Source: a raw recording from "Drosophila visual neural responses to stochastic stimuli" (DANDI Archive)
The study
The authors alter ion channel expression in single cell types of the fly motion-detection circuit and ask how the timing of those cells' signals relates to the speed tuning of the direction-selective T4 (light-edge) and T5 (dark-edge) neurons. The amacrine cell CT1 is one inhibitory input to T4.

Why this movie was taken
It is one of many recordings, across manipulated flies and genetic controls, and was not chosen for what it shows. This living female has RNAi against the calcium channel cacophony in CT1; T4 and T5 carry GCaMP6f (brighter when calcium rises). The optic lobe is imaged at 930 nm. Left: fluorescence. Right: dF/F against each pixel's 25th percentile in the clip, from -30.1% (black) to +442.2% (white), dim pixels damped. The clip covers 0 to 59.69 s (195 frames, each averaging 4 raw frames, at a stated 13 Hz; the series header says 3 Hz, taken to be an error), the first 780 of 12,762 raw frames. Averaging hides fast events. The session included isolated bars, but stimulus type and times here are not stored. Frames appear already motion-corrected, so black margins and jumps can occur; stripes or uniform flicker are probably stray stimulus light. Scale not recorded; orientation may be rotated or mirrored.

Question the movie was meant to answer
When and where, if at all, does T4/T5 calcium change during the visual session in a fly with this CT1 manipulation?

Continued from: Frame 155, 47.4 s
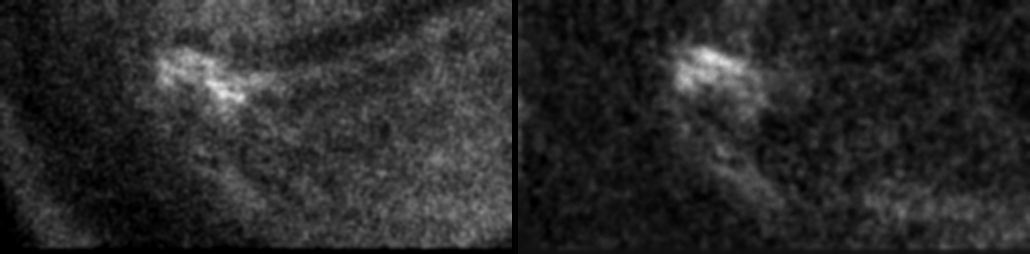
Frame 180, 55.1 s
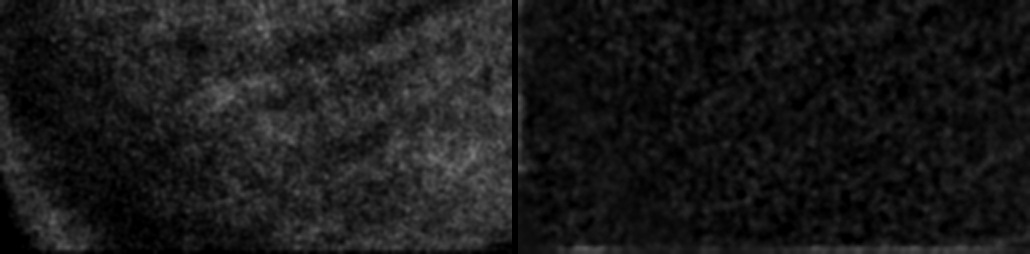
T4 and T5 finish the fourth sweep, may respond weakly once more, and return to rest. Recruitment first continues toward the far end of the dim zone: the leading group peaks near 330% at 47.7 s, a site beyond it near 200% at 48.0 s, and a last one at the neuropil edge at about 225% at 48.3 s. Each falls to less than half its peak within 0.3–0.6 s, and all are near baseline by about 49 s. This is the same handover between columns seen earlier in the sweep, ending as an edge or bar would leave them.

From 49.2 s a weaker signal appears at the end of the band, reaching about 85% at 49.8 s, and the far corner rises to about 75% by 50.8 s and stays up for roughly 2 s. The resting bands look sharper then, so a focus change cannot be ruled out. However, the inactive tissue shifts little, and another CT1-knockdown fly responds clearly at the same session time, so a second weak, stimulus-driven response is more likely. Near-rest activity returns by 52.6 s. A short oblique process in the resting fluorescence at 53.8 s has almost no dF/F and is probably resting GCaMP6f coming into focus.

Despite CT1 knockdown, T4/T5 show no strong sustained activity after the sweep. If the 11–12.5 s recurrence holds, their next response should begin near 57–58 s.

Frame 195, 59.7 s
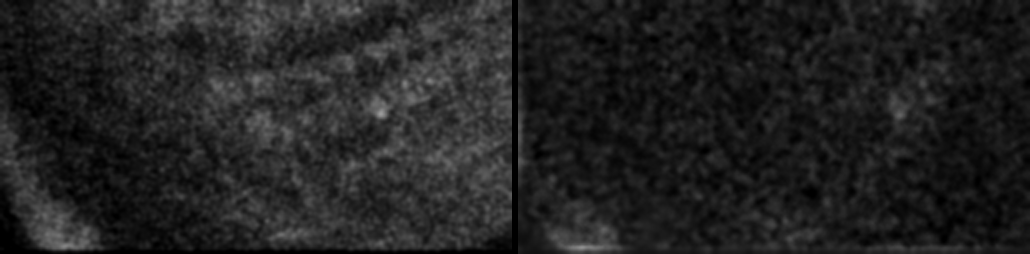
T4/T5 stay at rest until about 57 s, then start a fifth response as the clip ends. The rim and thin processes brighten weakly by 58.2 s. By 59.1 s one end of the rim reaches about 110% dF/F, and a fine process beside the dim zone and a small terminal-like site in the band are lit. The process then fades and the rim weakens, but the small site keeps its position at about 80–95% from 58.8 to 59.7 s, with a faint extension along the band.

The onset is roughly 12–13 s after the fourth episode's. Calcium also rises between 57.5 and 59.5 s in two other CT1-knockdown flies and two control flies, so this is probably a response to a shared stimulus schedule rather than chance or movement alone. The rim takes part, as it did in the first and third episodes, which points to T4. No sweep is visible yet, and a focus change may add to the rim's widening.

Across the clip, T4/T5 in this CT1-knockdown fly respond in local, mostly sequential bouts separated by quiet. The same broad timetable appears in control flies, so the bouts themselves are not produced by the knockdown. Whether it alters response size or timing requires many flies and the stimulus records.

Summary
T4 and T5 compare differently timed inputs from neighbouring columns, and CT1 supplies part of the inhibition. Their GCaMP6f stayed near rest until about 8.5–9 s, then rose in local bouts starting near 9, 22, 33 and 46 s, with a weak fifth from about 58 s. Two sweeps crossed central arbors away from the rim (about 12.0–13.2 and 23.7–25.8 s). Two others ran toward the rim in the next band, beside the dark gap (33.8–35.4 and 45.8–48.3 s). Most swept clumps lost most of their signal within 0.3–0.6 s as neighbours were recruited, as expected when an edge or bar crosses retinotopic columns. An oblique strip lit in order along its length at 14.2–15.4 s, and a stationary far group stayed active for about 2 s at 10–12 s and again at 37–39 s. Two other CT1-knockdown flies and two control flies become active in broadly the same time windows, so the bouts probably follow a shared stimulus programme, although its content is not stored.

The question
T4/T5 calcium clearly changes, in bouts roughly 11–12.5 s apart, in clumps along the central arbors, the band beside the dark gap and its far part. The best evidence is at 12.0–13.2, 24.0–25.5, 33.8–35.4, 37.2–39.1 and 46.2–48.3 s; 13.8 s shows a bout fading, and 0.0 and 44.0 s show rest. The inactive tissue shifts by far less than a clump's width, so sideways movement does not explain the sweeps; small focus changes remain possible. The weak signals at 49.2–51.7 and 58–59.7 s are probably real, since other flies respond at the same times. The movie cannot link responses to particular stimuli or prove which cells are T4 and which T5. Because control flies share the timetable, it also cannot show what CT1 knockdown changes; that needs stimulus records and many flies.

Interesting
First, opposite sweeps used different bands. The two running away from the rim lay one band farther from the dark gap than the two running toward it. Direction-tuned T4/T5 subtypes end in separate lobula plate layers (PMC7240302), and the deepest lobula plate columns view the rear of the visual field (PMC6797552). If the rim is medulla, these are probably neighbouring layers for front-to-back and back-to-front motion. I am moderately confident; aligning responses to bar directions would test it.

Second, the rim and the far corner took turns. The rim rose strongly in the first and third sweeps (local peaks near 400% and 240%) and stayed at rest in the second and fourth, when the corner patch rose instead. T4 dendrites lie in medulla layer 10 and T5 dendrites in lobula layer 1 (PMC7240302), so light edges may have driven the first and third sweeps and dark edges the others. Fine processes linked clumps with the rim or the corner accordingly (34.8–35.1, 24.9–25.5 and 46.2–47.1 s), as axons would. I am moderately confident; in one control fly the rim also rose, more weakly, in the second and fourth bouts. Labelling T4 or T5 alone would settle it.

Third, the far group's brightest clumps stayed lit for about 2 s in the same places in two bouts, whereas row clumps faded within 0.6 s. A control fly also has stationary sites active for 2 s or more, so weakened CT1 inhibition is not needed to explain this; continued drive, perhaps from motion along another axis, is enough. Identical bars shown to knockdown and control flies, with unaveraged frames, would test it.

